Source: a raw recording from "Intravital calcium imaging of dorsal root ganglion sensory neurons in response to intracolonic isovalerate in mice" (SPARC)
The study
The authors expose the L6 dorsal root ganglion of isoflurane-anaesthetised NaV1.8-GCaMP6s mice by laminectomy, stabilise the spine and image by confocal microscopy at baseline and after isovalerate (200 µM) is given into the colon through a rectal catheter. They test whether it alters sensory neuron activity and whether serotonin signalling is involved; a separate group gets alosetron (5-HT3 receptor antagonist) 10 minutes beforehand. Males and females are used.

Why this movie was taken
It is one raw recording of many, from the isovalerate enema group (no alosetron), and was not chosen for what it shows. Another file from this mouse, Image2.tif, exists. Grey is GCaMP6s in NaV1.8 neurons, brighter when calcium rises. Single panel, 434 frames, about 1 per second, 0 to about 440 s; 1.66 µm per pixel. Lightly smoothed, gamma 0.7, one contrast for the whole movie, so brightness cannot be compared between movies. Movement is not corrected. The enema time, and whether this file covers baseline, enema or a later step, are not recorded.

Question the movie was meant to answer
Does calcium in individual L6 sensory neurons change during the recording, and if so, in which cells, when and for how long?

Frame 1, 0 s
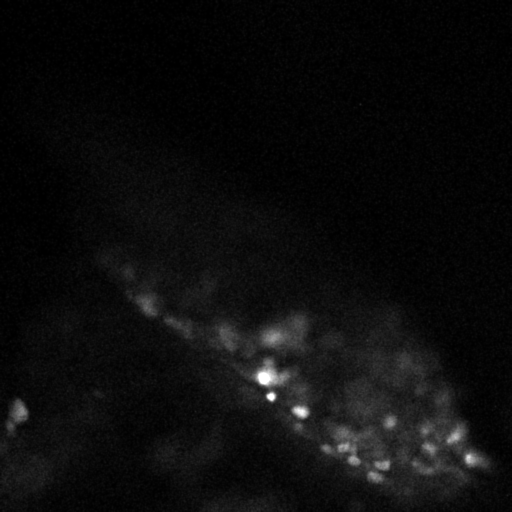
The L6 dorsal root ganglion houses the cell bodies of sensory neurons, each sending one axon branch to the periphery and another to the spinal cord. Only a minority of L6 neurons normally innervate the colon; the rest serve skin, muscle and other viscera. NaV1.8 marks mostly nociceptors, including many colonic afferents. When spikes reach a soma, voltage-gated calcium channels open and GCaMP6s brightens, then fades over seconds as calcium is cleared. From other work, isovalerate, a bacterial metabolite, activates enterochromaffin cells, whose serotonin can excite afferents through 5-HT3 receptors; the alosetron group tests that link. Whether isovalerate is already present here is unknown.

At this moment the ganglion shows uneven resting signal. Compact somata line one margin and cluster toward one end, while hazier neurons in the interior probably lie out of focus. Two neighbouring marginal cells and a third nearby stand out most. They may be firing, but strong reporter expression, better focus or calcium loading after surgical injury would look the same in one frame. No cell can yet be called responsive: that requires a rise and fall in one soma that its neighbours do not share, since shared changes would suggest tissue movement.

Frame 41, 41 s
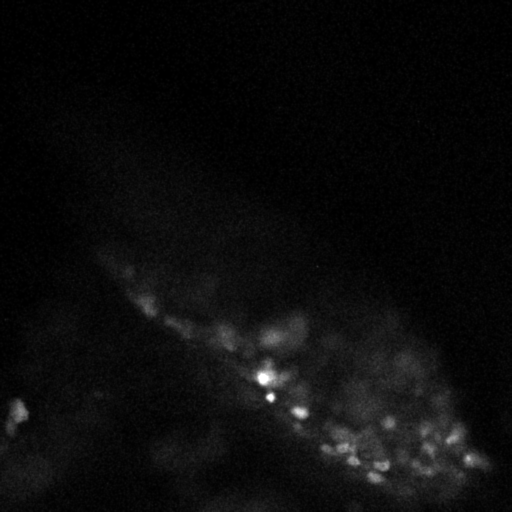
Most of the ganglion stays close to its resting state for these 41 s, but a few weakly labelled neurons at the clustered end already fire. A hazy neuron near the lower edge of that end roughly triples its GCaMP6s signal at about 22 s and is back to rest by 27 s. A small neuron wedged in the marginal cluster rises slightly at the same moment, and a faint neuron beside the small rounded soma just inside the cluster doubles at about 26 s. Each rise is confined to one soma and gone within seconds, which fits a short burst of spikes and prompt calcium clearance.

The smaller of the two brightest marginal cells and their nearby neighbour keep nearly the same signal, so strong expression, good focus or lastingly high calcium explains them better than a burst. The largest declines slightly. The outermost cell loses close to a third of its signal and a hazy interior neuron about a quarter; slow smooth losses like these could be defocus, bleaching or falling calcium, not separate responses.

This stretch gives a mostly quiet reference, but does not show whether isovalerate has reached the colon.

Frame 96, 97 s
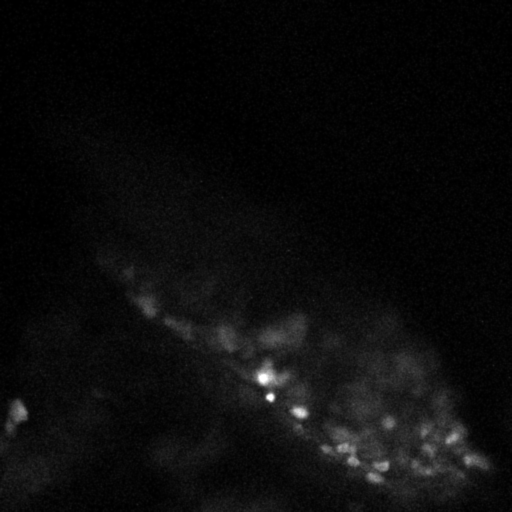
Four well separated neurons raise calcium together at about 70 s, the first coordinated activity in the ganglion. One small neuron in the marginal cluster, wedged between a pair of somata and the cell just below them, gives the strongest response: after a weak rise at 66 s, its GCaMP6s signal jumps within a second at 70 s, stays near maximal until 76 s, is well down by 80 s, peaks again at 83 s and is near its earlier level by 97 s. The hazy neuron at the clustered end starts at 69 s, a deep interior neuron at 70 s and one far marginal soma at 70 to 71 s. These three halve within about 2 to 4 s, as expected for one short burst and quick calcium clearance, whereas the wedged neuron's plateau points to several seconds of firing.

Neighbouring somata keep their signal and the tissue barely moves, so a focus shift explains this poorly. Near-simultaneous onset in distant cells suggests a shared input rather than independent spontaneous firing, but neither its source nor the enema time is known.

A hazy interior neuron loses about a quarter of its signal and the outermost cell a fifth, smoothly, through slow defocus, bleaching or falling calcium. Most other visible neurons show no clear response.

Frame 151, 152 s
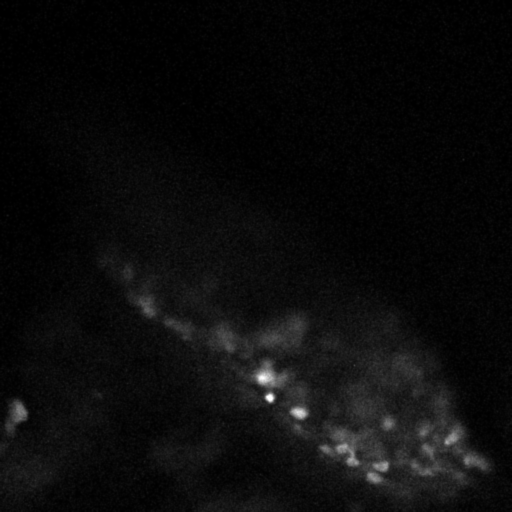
The small wedged neuron in the marginal cluster settles into repeated firing. Its GCaMP6s signal peaks at about 107, 119, 134 and 144 s, each time well above rest, and has largely faded by 152 s, leaving a faint residue between its neighbours. The touching somata keep their shape and signal, which again argues against a focus shift.

The peaks lie only 10 to 15 s apart and are weaker than the response at 70 to 76 s, so the cell has moved from one intense discharge to smaller, unevenly spaced bursts, each probably followed by partial calcium clearance. Such repetition could come from intrinsic or injury-related firing, or from rhythmic input such as gut or bladder contractions. It does not identify isovalerate as the cause, and this cell's target is unknown.

Two other neurons fire briefly at other times: the hazy neuron at the clustered end at 111 s, and the faint one beside the small rounded soma around 136 to 142 s. The deep interior and far marginal cells stay quiet, so the coordinated response does not recur here. The largest marginal soma dims by about 15%, perhaps through bleaching, defocus or falling calcium.

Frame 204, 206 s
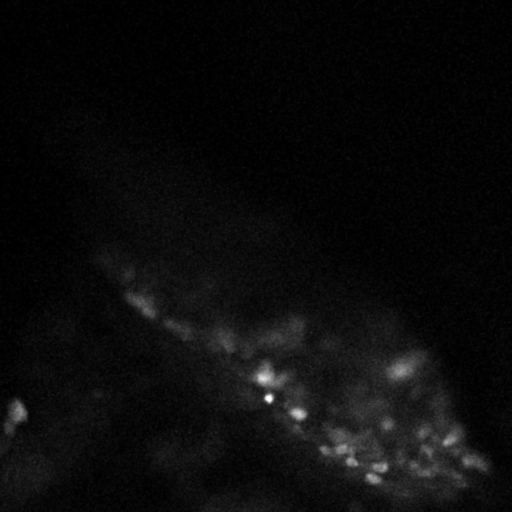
A neuron deep in the ganglion's interior above the clustered end shows a strong, lasting calcium rise. Its GCaMP6s signal more than doubles within a second at about 201 s, reaches its maximum by 204 s and still stands well clear of its surroundings at 206 s, whereas its response near 70 s had halved within 3 s; this time the cell probably keeps firing. Nearby somata stay put and keep their signal, so a focus shift is unlikely. The blurred, elongated glow suggests a cell out of focus, with an adjoining neuron probably contributing by 206 s.

Other cells lead into and accompany this rise. The small wedged neuron fires weakly at 164 s and strongly at 194 s, the hazy neuron at the clustered end peaks at 196 s, and one far marginal soma and the faint neuron beside the small rounded soma rise briefly at 205 s. Activity thus gathers over about 12 s in neurons that were mostly quiet for the 40 s before.

This clustering in time favours a shared or building input over isolated spontaneous firing, but colonic input, another L6 target or movement cannot be told apart. Most other visible neurons remain steady.

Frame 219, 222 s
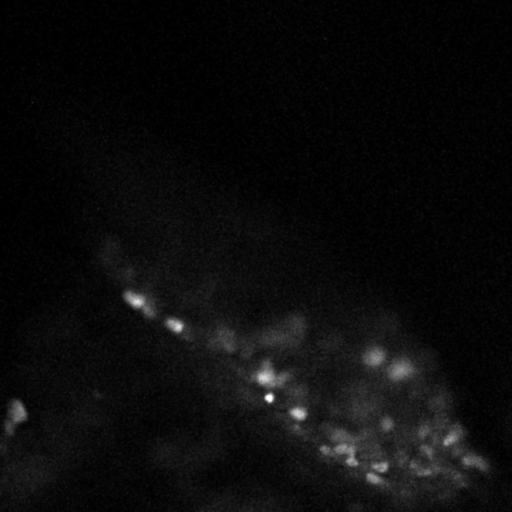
The ganglion reaches its widest coordinated activity so far. At its far marginal end, two separate somata raise calcium almost in step: both are still dim at 209 s, clearly up by 211 s and remain elevated at 222 s. In the first, only one soma of a touching pair brightens, so defocus is unlikely. The second dips near 218 s and recovers, perhaps a renewed burst. A much fainter neuron farther out along the margin is raised over the same seconds. Such synchrony suggests a shared input, though coupling through satellite glia, reported to be enhanced in ganglia after injury or inflammation (PMC9916822), remains possible.

The deep interior neuron stays bright 21 s after its rise. Since it cleared a brief burst within seconds near 70 s, continued firing is more likely than slow clearance. The extension beside it is a separate neuron that peaks at 207 and 213 s and then fades. On the opposite side another rounded neuron rises weakly at 210 s and strongly from 219 to 222 s.

The small wedged neuron fires modestly at 210 and 219 s. The brightest marginal cells and most of the cluster show no rise, so activation is selective. This recruitment could fit a colonic stimulus, but without the enema time the trigger is unknown.

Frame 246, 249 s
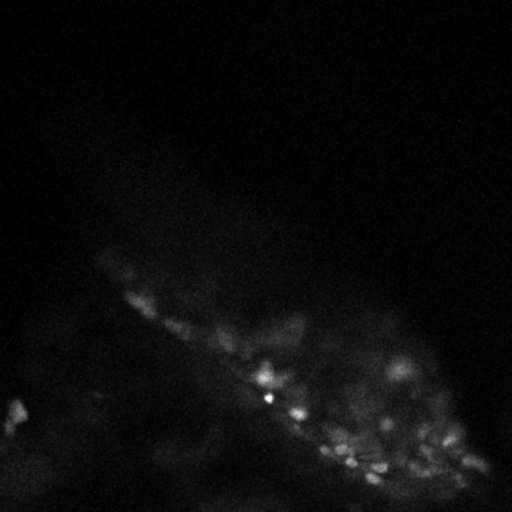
The recruited neurons now separate by firing pattern, and most fall back toward rest. The rounded interior neuron loses most of its 222 s peak within about 4 s, brightens again at 238 s and is back to rest by 249 s, so it probably fires short bursts with quick calcium clearance. The neuron adjoining the deep cell on the other side also fires twice more, at 231 and 235 s. The deep interior neuron itself stays elevated, slightly weaker, 48 s after its rise; continued firing is more likely than one slow decay, because the same cell cleared a brief burst within seconds near 70 s.

The two far marginal somata started together but end apart: one is dim by 236 s, while the other partly recovers around 236 to 240 s and then fades. This fits a shared trigger followed by independent firing better than tight coupling.

The small wedged neuron falls from its burst at 219 s, rises slightly at 236 s and is at rest by 249 s. The small bright marginal cell and its neighbour keep their signal, so a general focus change cannot explain these events. The returns show transient activation, but the trigger remains unknown.

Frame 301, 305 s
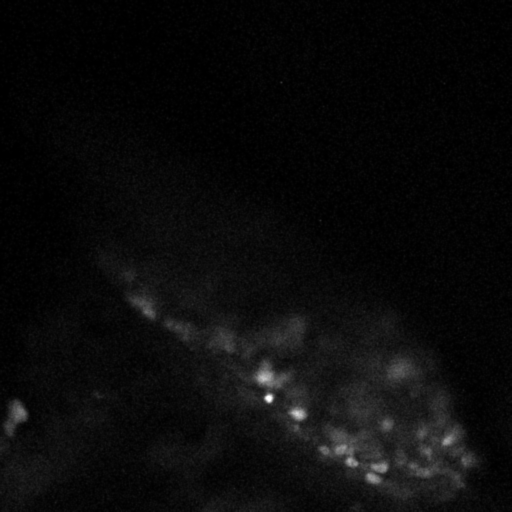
The ganglion drifts back toward rest, but several neurons already known to be active fire again, three of them together near 258 s. At the far margin, the soma of the touching pair that rose at 210 s brightens from 257 s and is mostly down by 267 s while its partner changes little, as expected for a brief burst and rapid clearance. The small wedged neuron fires repeatedly between about 255 and 265 s. The deep interior neuron, which had been sinking, jumps up at 259 s, and the faint neuron beside the small rounded soma gives a small rise then too. The other far marginal soma stays quiet, so whatever these cells share does not recruit the same set each time.

The deep interior neuron then weakens, partly recovers at 278 s, shows smaller bumps near 292, 297 and 302 s, and remains raised at a lower level by 305 s. Repeated rebounds fit renewed firing better than a single slow decay.

The outermost cell loses its outer part between about 287 and 303 s while its neighbours do not move, more likely through local defocus or overlying tissue or fluid than falling calcium. No strong new responder appears, so the wave of 201 to 222 s has not grown into sustained, widespread activation.

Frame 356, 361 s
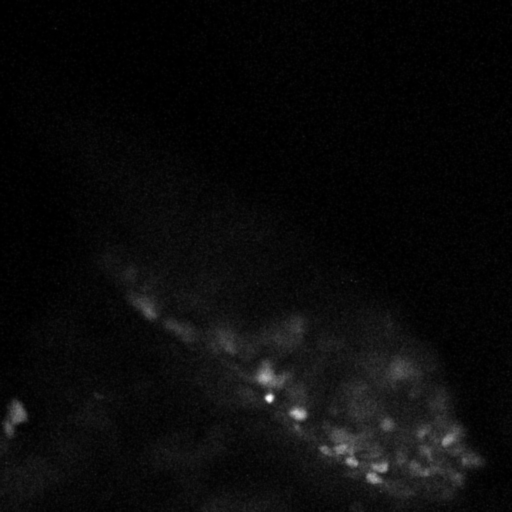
The ganglion produces a second, shorter round of coincident firing, in two steps and in neurons already known to be active. First the small wedged neuron fires strongly at 316 to 317 s, its largest response since 70 to 76 s, with the hazy neuron at the clustered end rising at 318 s and the deep interior neuron at 319 to 321 s. Then the deep neuron rises again from 328 s, both far marginal somata jump together at 330 s, and the wedged neuron fires at 327 and 333 s. The nearby bright marginal cells show no matching rise and the tissue hardly moves, so neither defocus nor a general brightness change explains this.

Recovery differs by cell: the wedged neuron and the far marginal soma nearer the cluster are mostly down by 342 s, the farther one is still raised then and down by 352 s, and the interior neuron holds a plateau until about 352 s before sinking by 361 s. Shared onset with separate decays suggests a common input with different burst lengths.

The order, wedged and end neurons before the deep cell and then the far marginal pair, resembles the one from 194 to 211 s. That makes chance less likely, though the source could be colon, bladder, movement or an experimental step. The inner part of the outermost cell recovers by about 320 s; its outer part stays mostly lost.

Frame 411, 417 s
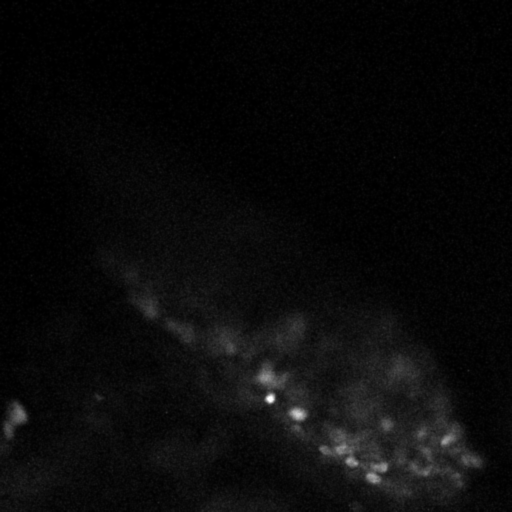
The ganglion spends most of this interval quiet, with no repeat of the coincident firing seen near 70, 194 to 222, 258 and 317 to 333 s. The far marginal cells show no new rise.

The deep interior neuron shows one small bump at 364 s, then sinks gradually to little more than haze by 417 s, without the rebounds seen earlier. Its firing has probably stopped or become sparse while calcium is cleared; slight defocus may add to the loss.

One small neuron in the marginal cluster fires alone at 398 s: it lies between the two somata of the pair beside the wedged neuron, roughly doubles its GCaMP6s signal and is back to rest by about 402 s. The wedged neuron itself stays at rest throughout. The faint neuron beside the small rounded soma also rises briefly at 389 to 392 s. Such isolated events show that local or private drive continues when the shared activity is absent.

The largest bright marginal soma dims by nearly a fifth, and from about 390 s the partner in the far touching pair loses a third of its signal while some neurons in the cluster brighten. These slow, opposite changes fit a drift in focus better than falling calcium. The lull fits intermittent rather than sustained activation, but does not identify the trigger.

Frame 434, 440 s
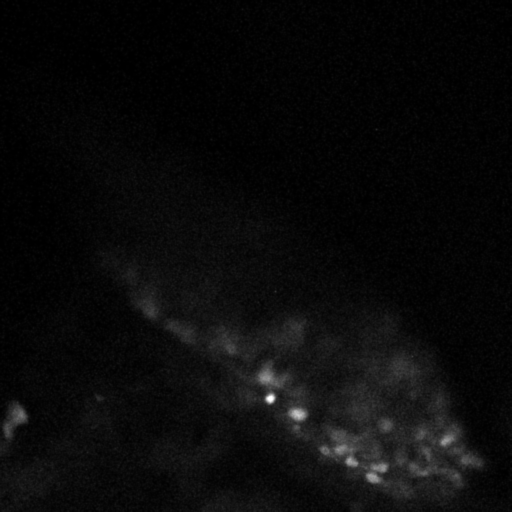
The ganglion ends the recording close to rest: from 417 to 440 s none of the main responders shows a calcium rise and fall. Two weak, single-cell events remain, one in a small neuron at the upper side of the clustered end at 419 s and one in the faint neuron beside the small rounded soma at 430 s. The deep interior neuron stays at the level of the surrounding haze, so its calcium has probably settled after the long decline. The small wedged neuron and the far marginal cells do not fire again, and the brightest marginal somata hold their signal. The small rounded neuron softens slightly while others in the cluster change outline, which fits a small focus or tissue shift better than falling calcium.

Over the whole recording, then, calcium changed in about ten visible neurons, mostly as bursts lasting several to about 20 s, with two far marginal cells up for longer and the deep interior neuron raised for minutes. Coordinated activity appeared briefly near 70 s, peaked between about 194 and 222 s, partly recurred near 258 and 317 to 333 s, then subsided. An intermittent shared input is plausible, but without the enema time or identified colonic afferents, isovalerate and serotonin cannot be credited.

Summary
The L6 ganglion holds sensory neuron somata; spikes reaching a soma open calcium channels, so GCaMP6s brightens, then fades as calcium is cleared. Here most visible neurons stayed near rest. Small single-cell events came first, at 22 and 26 s. At about 70 s four separated neurons fired together: the small wedged neuron of the marginal cluster, a hazy neuron at the clustered end, the deep interior neuron and one far marginal soma. The wedged neuron then fired repeatedly to 144 s. A larger wave followed: wedged and end neurons at 194 to 196 s, the deep interior neuron from 201 s, its adjoining neuron at 207 s, two far marginal somata from 210 s and a rounded interior neuron at 222 s. Most faded by 249 s. The wedged, deep and one far marginal neuron coincided again near 258 s, and a second round ran from 317 s (wedged, end, then deep) to 330 s (both far somata). The deep neuron declined in steps until about 417 s, and the ganglion ended quiet. Recruitment was selective, temporary and repeated, suggesting shared input.

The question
Yes, calcium changes in individual neurons. Nine respond clearly: the wedged neuron (22 to 348 s, many bursts), the end neuron (22, 71, 111, 196, 318 s), the deep interior neuron (71 s briefly, then 201 s to roughly 400 s), two far marginal somata (one at 71, 205, 210 to 250, 260 and 330 to 350 s; the other at 210 to 240 and 330 to 342 s), the rounded interior neuron (222 and 238 s), the neuron adjoining the deep cell (207 to 236 s), the faint neuron beside the small rounded soma (briefly, from 26 to 430 s) and one between the paired somata (194, 335, 398 s). Most bursts last several to about 20 s. Comparing 64, 71, 152, 222 and 440 s shows it best. The movie answers the question partly: timing is clear in these cells, but weak or out-of-focus responses could be missed. It cannot attribute them to isovalerate or serotonin.

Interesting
1. Separated neurons fire together more often than chance: giving each cell's events a random time offset did not reproduce the observed overlap in 1,000 trials. In the same mouse's other file, the wedged, deep, rounded and one far marginal neuron fire at nearly the same frame numbers, with different fine structure and focus. If the two files have the same frame rate and are separate runs, something repeated at a fixed time, such as an experimental step, probably drives much of this; spontaneous firing or free-running gut contractions would hardly repeat so closely. Synchronous bursts also occur in one alosetron mouse and another isovalerate mouse, at other times, so synchrony alone does not show isovalerate or 5-HT3 signalling. Confidence is high for synchrony, low for cause. The protocol log, colonic and bladder pressure, retrograde tracing and a vehicle enema would settle it.

2. The deep interior neuron stays raised for minutes, although near 70 s it halved within about 3 s, much like its rounded neighbour at 222 s. Slow clearance is therefore not a fixed property of this cell, and the rebounds favour prolonged firing; slower clearance after a heavy calcium load could still shape the final decline. Confidence is high for the difference, moderate for firing. Recording its spikes would test this.

3. Some cells start high and dim smoothly: over the whole recording the largest bright marginal cell loses about 65% of its signal, one hazy interior neuron about 80% and the outermost cell about 65%, while the small bright marginal cell loses under 10% and a few somata brighten. Uniform bleaching cannot explain this. Focus drift is a strong candidate, since cells in the same mouse's other file brighten and dim over hundreds of frames in opposite directions; calcium recovering after surgery or earlier firing remains possible. Confidence is low. A calcium-insensitive reference label, volumetric imaging and a longer baseline would test this.

